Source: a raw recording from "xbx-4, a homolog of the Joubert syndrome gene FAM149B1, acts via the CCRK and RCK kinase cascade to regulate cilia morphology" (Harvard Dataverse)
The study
The authors study XBX-4, the worm homolog of the Joubert syndrome protein FAM149B1, in sensory cilia. The collection holds GFP time-lapses of AWA, amphid and phasmid cilia in wild type and dyf-18 mutants, made for kymographs and particle velocities. Recordings the authors filed as not moving or discarded are included, so movement should not be assumed.

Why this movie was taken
It is one of several recordings of AWA, an olfactory neuron in the head, in a live dyf-18(ok200) mutant; DYF-18 is the CCRK kinase. Grey is XBX-4::GFP, expressed from a gpa-4-derived AWA promoter (promoter and tag order inferred from the file name). Dendrites and tissue autofluorescence may also appear; no label identifies individual structures. Single plane, one channel (488 nm), 512 x 512 px, 0.133 µm per pixel; 82 frames, 0.302 s apart, 0 to 24.5 s, each the mean of 3 raw frames. No stimulus is recorded; age, immobilisation and orientation are unknown. Contrast is fixed (gamma 0.8), bright spots may clip, and bleaching is uncorrected. The stack was probably motion-aligned, so shifting black edges and whole-image jumps or rotations can be artefacts.

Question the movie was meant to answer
How is XBX-4::GFP distributed in AWA cilia without normal DYF-18, and does any of the signal move along them, in which direction and how fast?

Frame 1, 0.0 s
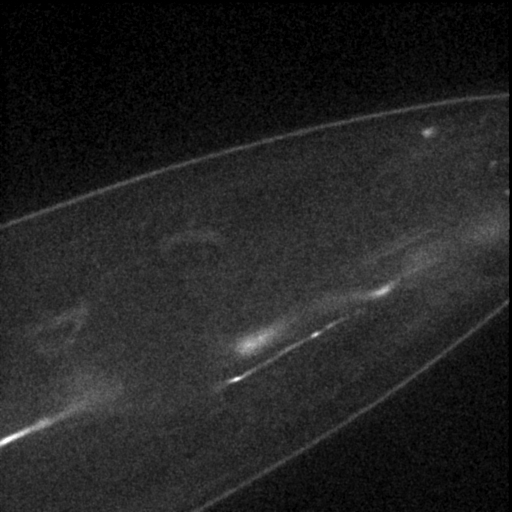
The AWA olfactory neurons send dendrites to the nose, where each ends in a cilium. In wild type, that cilium branches extensively within the amphid sheath and carries odorant receptors. Kinesin-2 motors normally carry IFT trains toward the tip and dynein-2 returns them, at roughly 0.5 to 1.3 µm/s in worm cilia. DYF-18 acts upstream of the MAK kinase DYF-5; in earlier work, losing it left AWA cilia greatly elongated and unbranched, with altered IFT motor distribution. The experiment asks where XBX-4 resides without DYF-18 and whether it travels like IFT cargo.

The head appears to narrow toward the upper right, so the nose probably lies that way. One sharp, unbranched process about 20 µm long carries XBX-4::GFP along much of its length, concentrated near its posterior end and at a second spot partway along. It fits an overlong mutant cilium, although a dendrite segment is possible, and its base cannot be assigned yet. A broader process beside it, with two enriched regions, lies mostly out of focus and may belong to the other AWA or be a dendritic ending. The intense fibre farther back could be a dendrite. XBX-4 is therefore unevenly distributed, but one frame cannot separate moving cargo from fixed accumulations.

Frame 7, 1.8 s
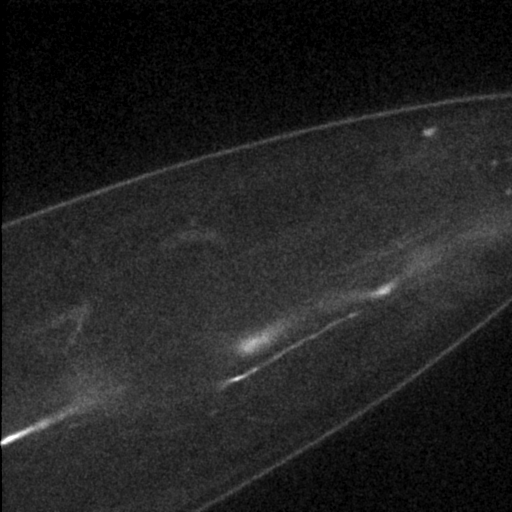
XBX-4::GFP is moving within this DYF-18-deficient neuron. The second spot on the sharp process travels steadily toward the presumed nose, covering almost 6 µm and weakening as it nears the visible end, where it may disperse or leave focus. Meanwhile a faint packet edges out of the posterior accumulation, from about 1 to 3 µm ahead of it between 0.6 and 1.8 s, at roughly half the first packet's speed. The accumulation itself and both enriched regions of the neighbouring process stay put, so whole-image shifts cannot explain either run.

Such directed, unpaused travel fits motor-driven transport rather than diffusion, probably kinesin-2 carrying XBX-4 on IFT trains. If so, both runs are anterograde and the fixed pool probably lies at the ciliary base. Vesicle transport along a dendrite remains possible.

By the recorded timing the main packet moves at about 3.1 µm/s. In other worm cilia IFT speeds up from about 0.5 µm/s near the base to just over 1 µm/s (PMC9300729), so this pace is about three times too fast and the time base deserves a check. One run shows that losing DYF-18 does not abolish XBX-4 movement, but not whether it is normal.

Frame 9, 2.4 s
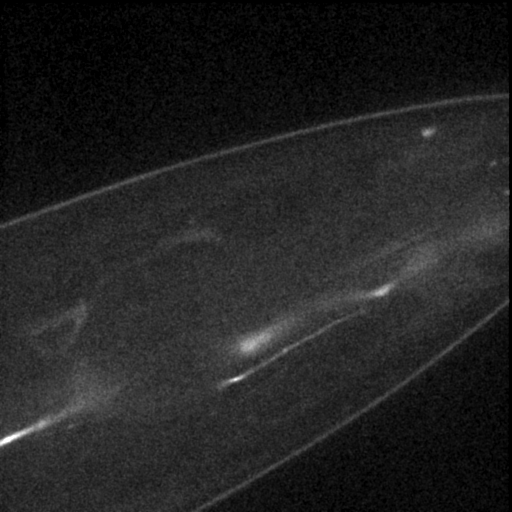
The moving XBX-4::GFP packet reaches the last visible stretch of the sharp process and fades there. Measured against the stationary enriched region of the neighbouring process, it advances roughly 0.9 µm toward the presumed nose by 2.1 s, matching its earlier pace. By 2.4 s only a trace remains, with no clear reversal. An IFT train coming apart at the ciliary tip would look like this, but the packet may also have left the focal plane: faint loops elsewhere in the head sharpen over the same interval, suggesting a small change in focus.

The posterior accumulation persists, while a weak new packet advances along the shaft from about 6 to nearly 8 µm ahead of it. A second train is therefore already under way as the first one ends, as expected where a ciliary base sends trains repeatedly, although this one cannot be traced back to the pool. The neighbouring process keeps both enriched regions, so much of its XBX-4 is probably anchored or exchanging slowly.

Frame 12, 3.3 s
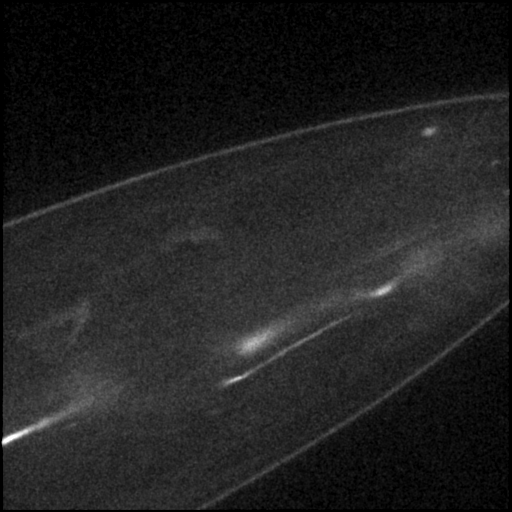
XBX-4::GFP is making a second run along the sharp process. The weak packet seen at 2.4 s keeps travelling toward the presumed nose, from nearly 8 to about 10 µm ahead of the posterior pool by 3.3 s, at close to the first packet's pace. It is much dimmer than the first one, so it is easily lost against the more evenly labelled shaft. A still fainter packet about 3 µm behind it advances too. Trains of different brightness on one track suggest that each carries a different XBX-4 load, or that some run slightly out of focus. No bright packet returns from the far end where the first one faded, so there is still no sign of retrograde transport, though dispersed XBX-4 could be missed.

XBX-4 also moves behind the pool. A patch about 2 µm posterior to it creeps forward at under 1 µm/s, as cargo arriving at a ciliary base from the dendrite side would. The pool and both enriched regions of the neighbouring process stay in place, so only part of the XBX-4 travels at any moment.

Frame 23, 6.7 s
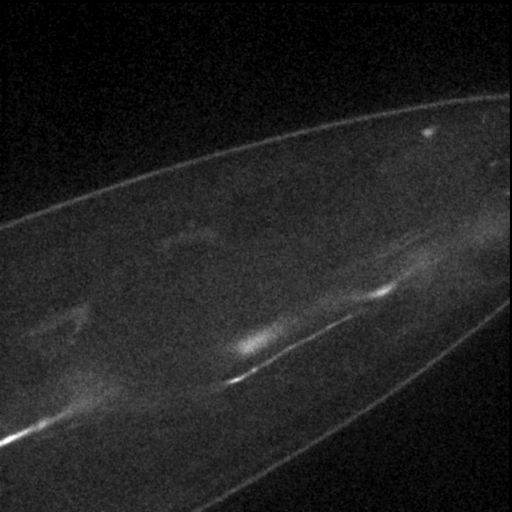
XBX-4::GFP runs along the sharp process in two dim packets, one about 3 µm behind the other. The leading one advances from about 10 to 17 µm ahead of the posterior pool by 5.7 s, and the trailing one from about 7 to 17 µm by 6.6 s. Both go toward the presumed nose at about 3 µm/s by the recorded timing, like the first run. Foci seen near the nose-facing end at 5.4 and 6.0 s belong to these successive packets, not to one stalled train, although a steadier patch about 15 µm along adds to them.

XBX-4 also leaves the pool. The patch approaching from behind merges with it by about 4 s and brightens it. A focus then pulls out ahead, from under 1 µm at 5.1 s to almost 3 µm at 6.7 s, at about 1.5 µm/s. In other worm sensory cilia, kinesin-II crawls across the transition zone and speeds up beyond it (PMC11043347). The slow start seen here therefore supports a ciliary base at the pool, with trains loading or waiting there before departure. A faint signal behind the pool, toward the posterior fibre, may be the connecting dendrite.

The neighbouring process keeps its enriched regions, consistent with a slowly exchanging XBX-4 pool.

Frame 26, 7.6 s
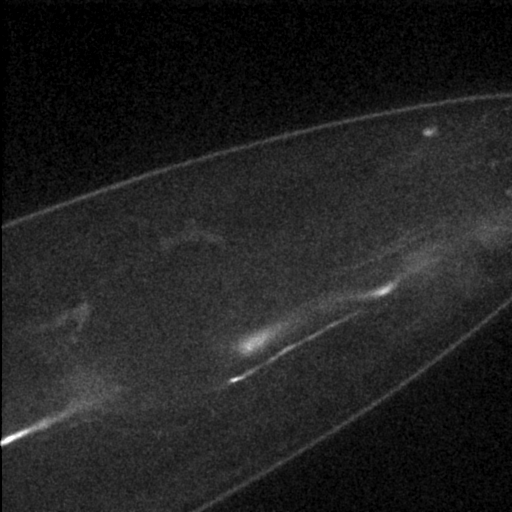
The XBX-4::GFP packet that has just left the posterior pool speeds up. It lies almost 3 µm ahead of the pool at 6.7 s, dims and spreads as it moves to about 4 and then 5 µm, and forms the rear of the brighter stretch at nearly 6 µm by 7.6 s, by then at close to 3 µm/s. A second focus about 2 µm in front of it makes the forward part of that stretch; it is already ahead of the pool at 6.7 s, so its own departure is not resolved. Acceleration soon after leaving a base-like pool is what IFT trains do in other worm cilia, where kinesin-II hands over to faster OSM-3 (PMC9300729). The motors here are not imaged, and AWA cilia lack clearly separate middle and distal segments (PMC9391949).

The pool is compact again once the packet has gone. The faint strand behind it weakens, leaving its link to the posterior fibre tentative. Both enriched regions of the neighbouring process persist, again favouring a large retained XBX-4 pool beside the moving fraction.

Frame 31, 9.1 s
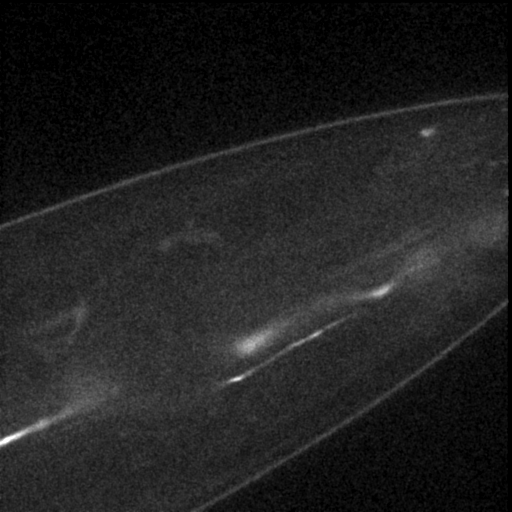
XBX-4::GFP runs toward the presumed nose as two bright packets in tandem on the sharp process. From 7.6 to 9.1 s the leading one advances from nearly 8 to about 12 µm ahead of the posterior pool. The trailing one goes from nearly 6 to about 10 µm, keeping roughly 2 to 2.5 µm behind. The fixed enriched region of the neighbouring process barely moves, so this is transport. The trailing packet is the one that left the pool between about 5 and 6.7 s, so cargo that had gathered at the presumed ciliary base is now well along the axoneme. It is a strong sign that the pool feeds trains.

Repeated travel in one direction, near 3 µm/s by the recorded timing, strengthens the case for motor-driven trains, probably kinesin-2 IFT. Two packets holding their spacing suggest the same motor set pulling each.

Another small brightening forms within the pool and creeps from its centre to its front edge, perhaps the next train assembling or waiting to cross the transition zone. No return movement is evident.

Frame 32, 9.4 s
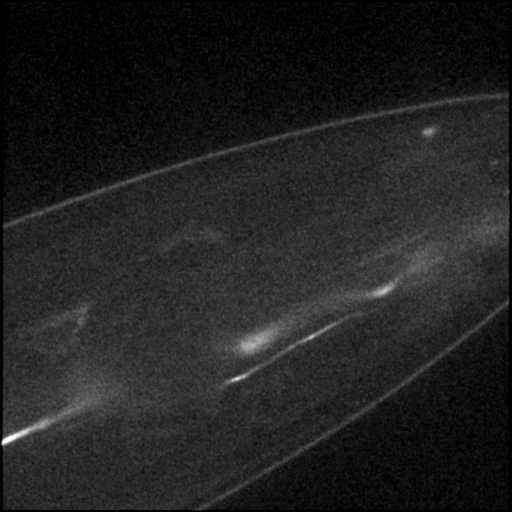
Both XBX-4::GFP packets continue toward the presumed nose without reversing. The leading one moves from about 12 to 13 µm ahead of the posterior pool and dims, while the trailing one moves from about 10.5 to 11.5 µm and becomes the brighter of the two. They briefly lie closer together, so the pair looks like one long patch with its main focus behind the earlier leader. Each step is about 1 µm, the same pace as before, so nothing suggests retrograde transport. The shift in brightness is probably a small change in focus or in how the packets overlap, rather than cargo passing from one train to the other.

The posterior pool and both enriched regions of the neighbouring process stay put relative to one another, again consistent with retained XBX-4. At the front edge of the pool the small brightening seen earlier has moved about 1 µm ahead of its centre. The posterior fibre's apparent displacement follows the image shift, so it is not evidence of dendritic movement.

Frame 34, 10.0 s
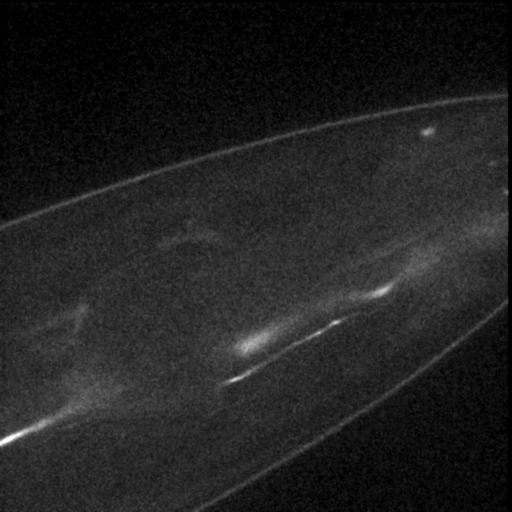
XBX-4::GFP is still moving toward the presumed nose in the DYF-18-deficient neuron, as two foci in tandem on the sharp process. At 9.7 s they are sharply separated by about 2.5 µm. Both advance roughly 0.8 to 0.9 µm by 10.0 s with their spacing kept, while the neighbouring process's enriched region stays put. Separate trains on one track, probably driven by kinesin-2, would do this. Their positions follow on directly from the closer pair at 9.4 s, so these are the same two packets. The step gives about 2.8 µm/s by the recorded timing, in line with the earlier runs.

A third, much fainter focus trails the pair by about 1.5 to 2 µm, hinting at a smaller train behind it.

The posterior pool persists, but its front edge is changing. The small brightening there moves from about 1 to 2 µm ahead of the pool's centre, as the previous packet did when it pulled away. No return movement is evident.

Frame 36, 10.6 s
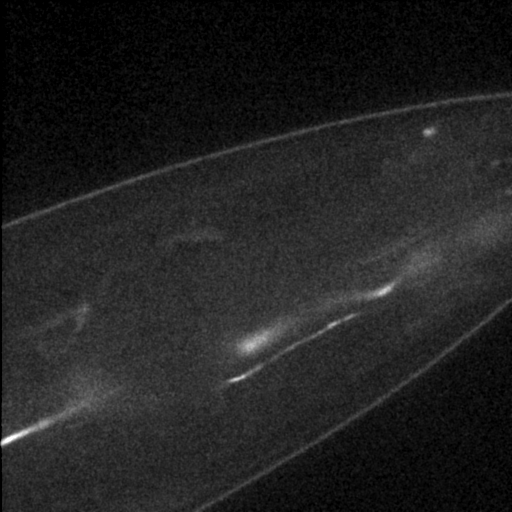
XBX-4::GFP keeps moving toward the presumed nose, and both foci on the sharp process can be followed through two more steps. Each advances about 2 µm by 10.6 s while staying roughly 2.5 µm apart, and the enriched region of the neighbouring process barely shifts. Two packets keeping pace on one axoneme are what kinesin-2-driven IFT trains would produce; diffusion would blur them and change their spacing. The pace is again about 3 µm/s by the recorded timing, so the unusually high value is systematic and not one odd packet.

The leading packet dims and stretches near the visible end, much as the first one did, leaving the trailing packet the more distinct. It may be unloading or leaving focus.

The posterior pool lengthens forward because a small, faint packet is pulling away from it, from about 2 to over 3 µm ahead at roughly 2 µm/s. It is the second packet to leave this pool slowly, which strengthens its reading as a ciliary base that loads trains. No return movement is evident.

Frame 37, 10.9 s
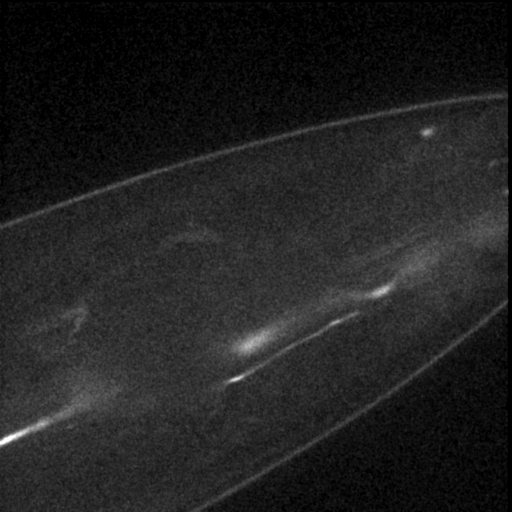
The trailing XBX-4::GFP packet keeps travelling toward the presumed nose. Relative to the almost fixed enriched region of the neighbouring process, it advances nearly 1 µm in this one step and stays a recognisable focus, matching its recent pace of about 3 µm/s by the recorded timing. Continued travel without a pause favours a processive motor, probably kinesin-2, even in the absence of normal DYF-18.

The leading packet is now only a weak stretch along the last visible part of the shaft, but its brightest point has still edged forward. Its XBX-4 may be dispersing at the ciliary tip or leaving the focal plane, and nothing distinct comes back.

The posterior pool loses much of the forward extension seen at 10.6 s and is compact again. The extension was a small packet drawing away. It dims to a faint trace about 4 µm ahead here, where the bright trailing packet also dimmed on its way out. That is consistent with cargo thinning out as it accelerates away from a ciliary base.

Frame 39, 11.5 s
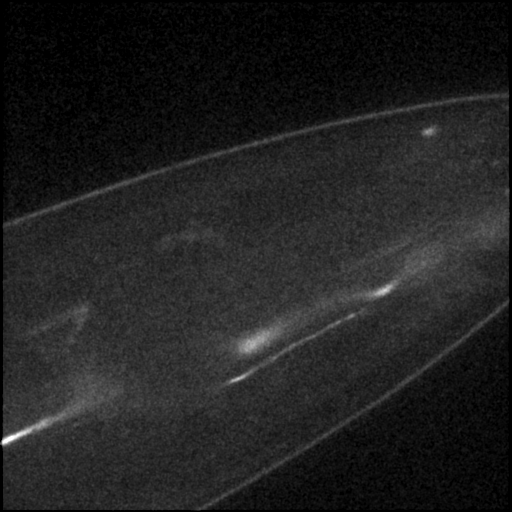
The trailing XBX-4::GFP packet nears the end of its run toward the presumed nose. Relative to the enriched region of the neighbouring process, it advances about 1 µm in each of the two steps, keeping its earlier pace of about 3 µm/s by the recorded timing. By 11.5 s it is a dimmer, drawn-out streak near the visible end. The leading packet briefly reappears as a small focus about 2 µm ahead at 11.2 s, then is lost, so at 10.9 s it had not yet fully dispersed.

Successive packets now fade in the same last stretch of the process. That points to a fixed place, either the ciliary tip, where IFT trains disassemble, or the point where the axoneme leaves the focal plane. No return movement is visible.

The next packet, which left the posterior pool at about 10 s, moves on from about 4 to 6 µm ahead of it. It is very faint, but it keeps the same direction and has sped up since it separated, as the earlier departing packet did. The pool therefore does release trains, though not all of its XBX-4 goes with them.

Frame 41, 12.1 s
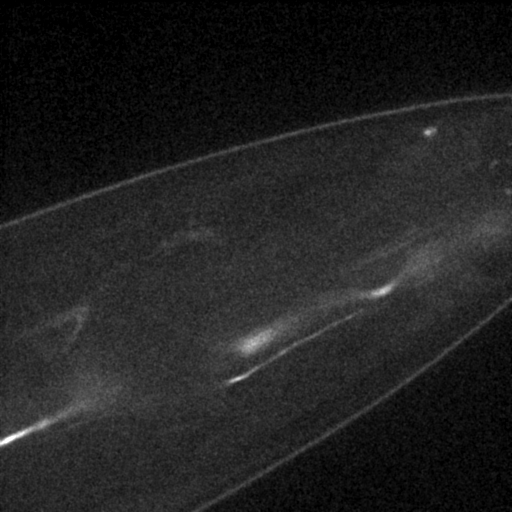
The trailing XBX-4::GFP packet reaches the nose-facing end of the sharp process. At 11.8 s it is a small, compact focus roughly 1 µm farther on, while the neighbouring process's enriched regions barely shift. It therefore keeps its pace up to the last visible stretch and is gone by 12.1 s, fading where the others did. This fits an IFT train coming apart at the ciliary tip, but the axoneme leaving the focal plane would look the same. The thin trace still near the end at 12.1 s is probably a weak packet following behind it, about 1 µm short of that point.

Nothing distinct turns back. On the shaft behind, the faint packet that left the posterior pool continues from about 6 to 7 µm ahead of it, near the usual pace, so a new train is under way as the last one finishes. The pool remains compact and in place. A very faint strand beside the posterior fibre at 12.1 s might be a second dendrite, but one frame is too little to link it to either process.

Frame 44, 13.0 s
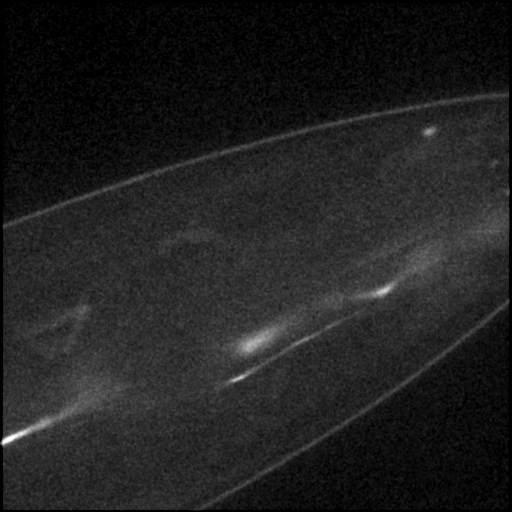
XBX-4::GFP makes another directed run along the sharp process, dimmer than the tandem pair. Its packet advances steadily from about 7 µm ahead of the posterior pool at 12.1 s to nearly 11 µm at 13.0 s, close to the earlier pace of about 3 µm/s by the recorded timing. It is the packet that crept out of the pool at about 10 s, so its slow departure and fast travel are two phases of one journey, as expected for an IFT train leaving the ciliary base. The nose-facing end, where the last packet faded, stays dim and sends nothing distinct back.

The posterior pool remains in place. A very faint tail behind it at 13.0 s again hints at a connecting dendrite. In the neighbouring process, the anterior enriched region gains a thin extension on its posterior side at 13.0 s. XBX-4 could be arriving there, but a slight focus change could equally bring more of the process into view.

The possible second dendrite noted at 12.1 s does not persist clearly, so that suggestion remains unsupported.

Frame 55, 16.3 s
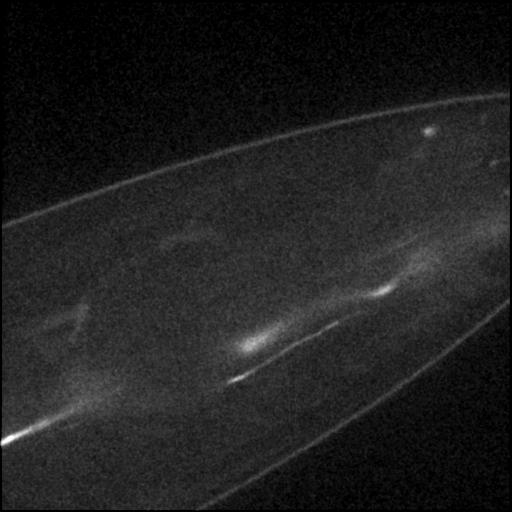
The dim XBX-4::GFP packet completes its run to the end of the sharp process. It advances from about 11 µm ahead of the posterior pool at 13.0 s to about 18 µm at 15.7 s, at about 3 µm/s by the recorded timing, while the neighbouring process's enriched regions hold position. It then disappears in the same last stretch as the earlier packets. From its slow exit at the pool it has therefore crossed nearly the whole visible process, a full base-to-end trip that fits a kinesin-2-driven IFT train. Nothing returns from the end.

By 16.3 s a brighter stretch remains about 15 µm along the shaft and ends sharply before the faint last segment. No packet can be traced into it. It lies where a steadier patch was seen before, so it is more likely XBX-4 held locally, or a part of the shaft in better focus, than a new train.

The posterior pool stays put, a little dimmer and longer. In the neighbouring process, the thin extension seen at 13.0 s is gone, arguing against lasting XBX-4 arrival there. The posterior fibre shows no packet I can follow, so transport along the presumed dendrite remains undocumented.

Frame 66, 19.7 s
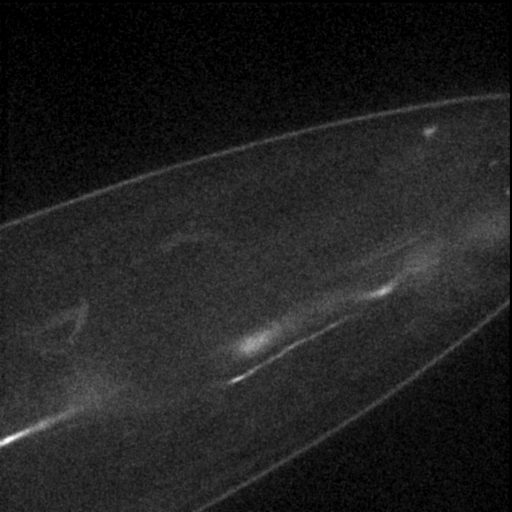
Directed XBX-4::GFP traffic on the sharp process pauses here. The bright forward stretch of 16.3 s loses its distinctness by 16.9 s. Weak foci then appear in the same place, about 15 to 16 µm ahead of the posterior pool, between about 17.8 and 19.1 s. They do not advance; at most they slip back by 1 to 2 µm, too faintly and briefly to call retrograde transport. XBX-4 held at one site, or a stretch of shaft in slightly better focus, would explain them better than passing trains. By 19.7 s the shaft is more evenly labelled.

The posterior pool and the neighbouring process's enriched regions persist, again fitting a retained XBX-4 population that does not depend on steady visible traffic. The pool sends out no recognisable packet, so the pause may begin with fewer or dimmer trains leaving the base, as well as any dispersal farther along.

A faint, straight strand lies beside the anterior part of the neighbouring process, as it has since the start, with little change in contrast. It may be part of another cilium or a dendrite, and it gives no sign of growth or XBX-4 arrival.

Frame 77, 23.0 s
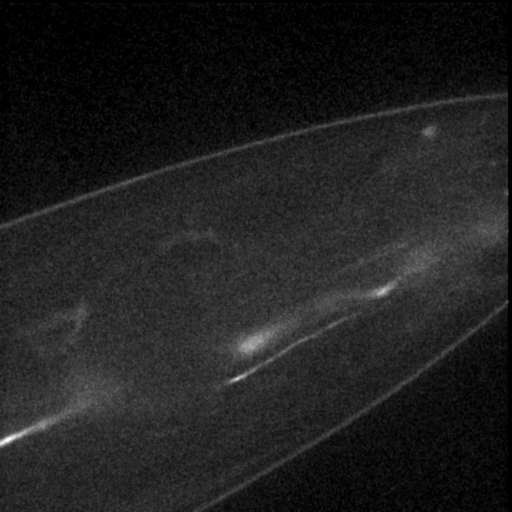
XBX-4::GFP holds its distribution here, with no directed run on the sharp process. Its signal is fairly even ahead of the posterior pool. A packet as bright as the dim one that ran from about 10 to 15.7 s would stand out against this shaft, so trains of that size have stopped for now. Weaker or closely spaced ones could still be passing, and this does not show that transport itself has ceased. Trains can enter in bursts, and a gap of several seconds need not mean a change of state. The nose-facing end of the process stays where the earlier packets faded, with no lasting signal beyond it and no growth.

The posterior pool and the neighbouring process's enriched regions persist, so these retained populations outlast the resolvable traffic. Neither enriched region sends out a packet. The faint strand beside the neighbouring process also persists, little changed, even as loops elsewhere in the head dim. It is therefore probably a real thin process, perhaps part of another cilium or a dendrite, but nothing moves along it that I can track.

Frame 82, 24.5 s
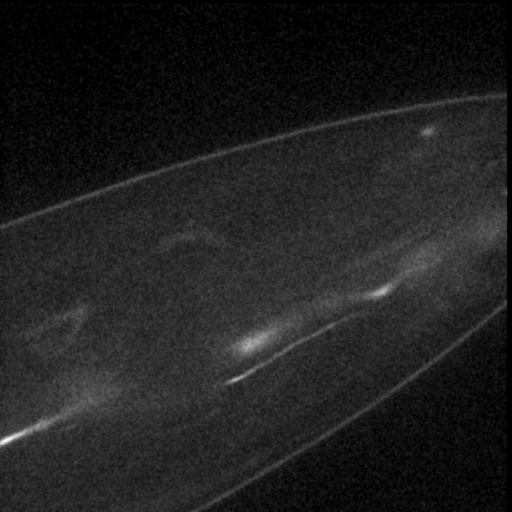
XBX-4::GFP ends the movie in its retained pattern, with no further run I can follow. Signal along the sharp process stays fairly continuous ahead of the posterior pool, which dims slightly and blends more smoothly into the shaft without releasing a distinct packet. The neighbouring process is also a little dimmer than at the start. Bleaching or a slight focus change could explain both, so neither shows XBX-4 being lost.

Over the whole recording, this DYF-18-deficient AWA neuron keeps stable XBX-4 pools while sending at least six packets toward the presumed nose, all before about 16 s. Two can be followed out of the posterior pool, slowly at first and then near 3 µm/s by the recorded timing, all the way to the visible end. Kinesin-2-driven IFT is the likeliest mechanism and the pool the likeliest ciliary base, but motor and base are inferred, and the speed is about three times that of other worm IFT. No clear return was seen, although dim or dispersed retrograde cargo could be missed, and only matched wild-type recordings can show what losing DYF-18 changes.

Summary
An AWA neuron lacking normal DYF-18 keeps most of its visible XBX-4::GFP in stable pools and sends packets along one thin, unbranched process about 19 µm long, probably an overlong cilium. At least six packets run toward the presumed nose, all before 16 s: a bright one at 0–2.1 s, two dim ones between about 1.8 and 6.9 s, a bright tandem pair that reaches the end at 11.2 and 11.8 s, and a dim one that ends at 15.7 s. After that, only standing or scattered foci appear.

Two packets can be followed from the posterior pool to the visible end. XBX-4 approaches the pool from behind, crosses it at under 1 µm/s, leaves at about 1.5 to 2 µm/s, then travels at 3 µm/s. IFT trains in other worm cilia also cross the base slowly and then accelerate (PMC11043347, PMC9300729), so the pool is probably a ciliary base and the traffic kinesin-2-driven IFT. The pool and the neighbouring process's two enriched regions persist to 24.5 s, so much of the XBX-4 there is anchored or replaced about as fast as it leaves.

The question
The movie answers this largely. XBX-4::GFP lies along the sharp process, concentrated in its posterior pool, and in two enriched regions of the neighbouring process, where nothing visibly moves. Some of it moves toward the presumed nose, in every run at 3.0–3.1 µm/s by the recorded timing. That is about three times the just over 1 µm/s measured for IFT cargo in other worm cilia (PMC9300729). A threefold timing error would explain it, but the acquisition record does not support one, and in another dyf-18 recording with the same stated timing packets move at roughly 0.7–1.8 µm/s, so the absolute speed is unsettled. No clear return appears; after 12 s a returning packet half as bright as the dimmest forward one should have been seen, but dispersed cargo would be missed. Motor, ciliary identity and nose direction are inferred. The process lies farther behind the nose than the AWA endings in the other recordings, so a dendrite segment is not excluded. The two wild-type recordings examined showed no clear tracks to compare, so the effect of losing DYF-18 remains unknown.

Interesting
1. Packets leave the posterior pool slowly, dim 3–5 µm ahead of it, then travel fast. They may cross a transition zone on kinesin-II and then pass to OSM-3, as in other cilia. The acceleration is clear; the motors are a guess. Two-colour imaging of each kinesin with a transition-zone marker would test it.

2. Packets fade in the same stretch, 18 to 19 µm from the pool (2.4, 11.2, 11.8 and 15.7 s). It could be the tip, where trains disassemble, or the point where the axoneme leaves focus. Repeated fading is fairly certain; its cause is not. Fast volumetric imaging with a membrane marker would separate them.

3. Resolvable traffic stops after 15.7 s although the pool remains. A gap between bursts, fewer trains loading, or dimmer cargo would each do this. Trains like the earlier ones are clearly absent; the reason is unknown. Longer recordings with an IFT protein in a second colour would show whether trains still run without XBX-4.

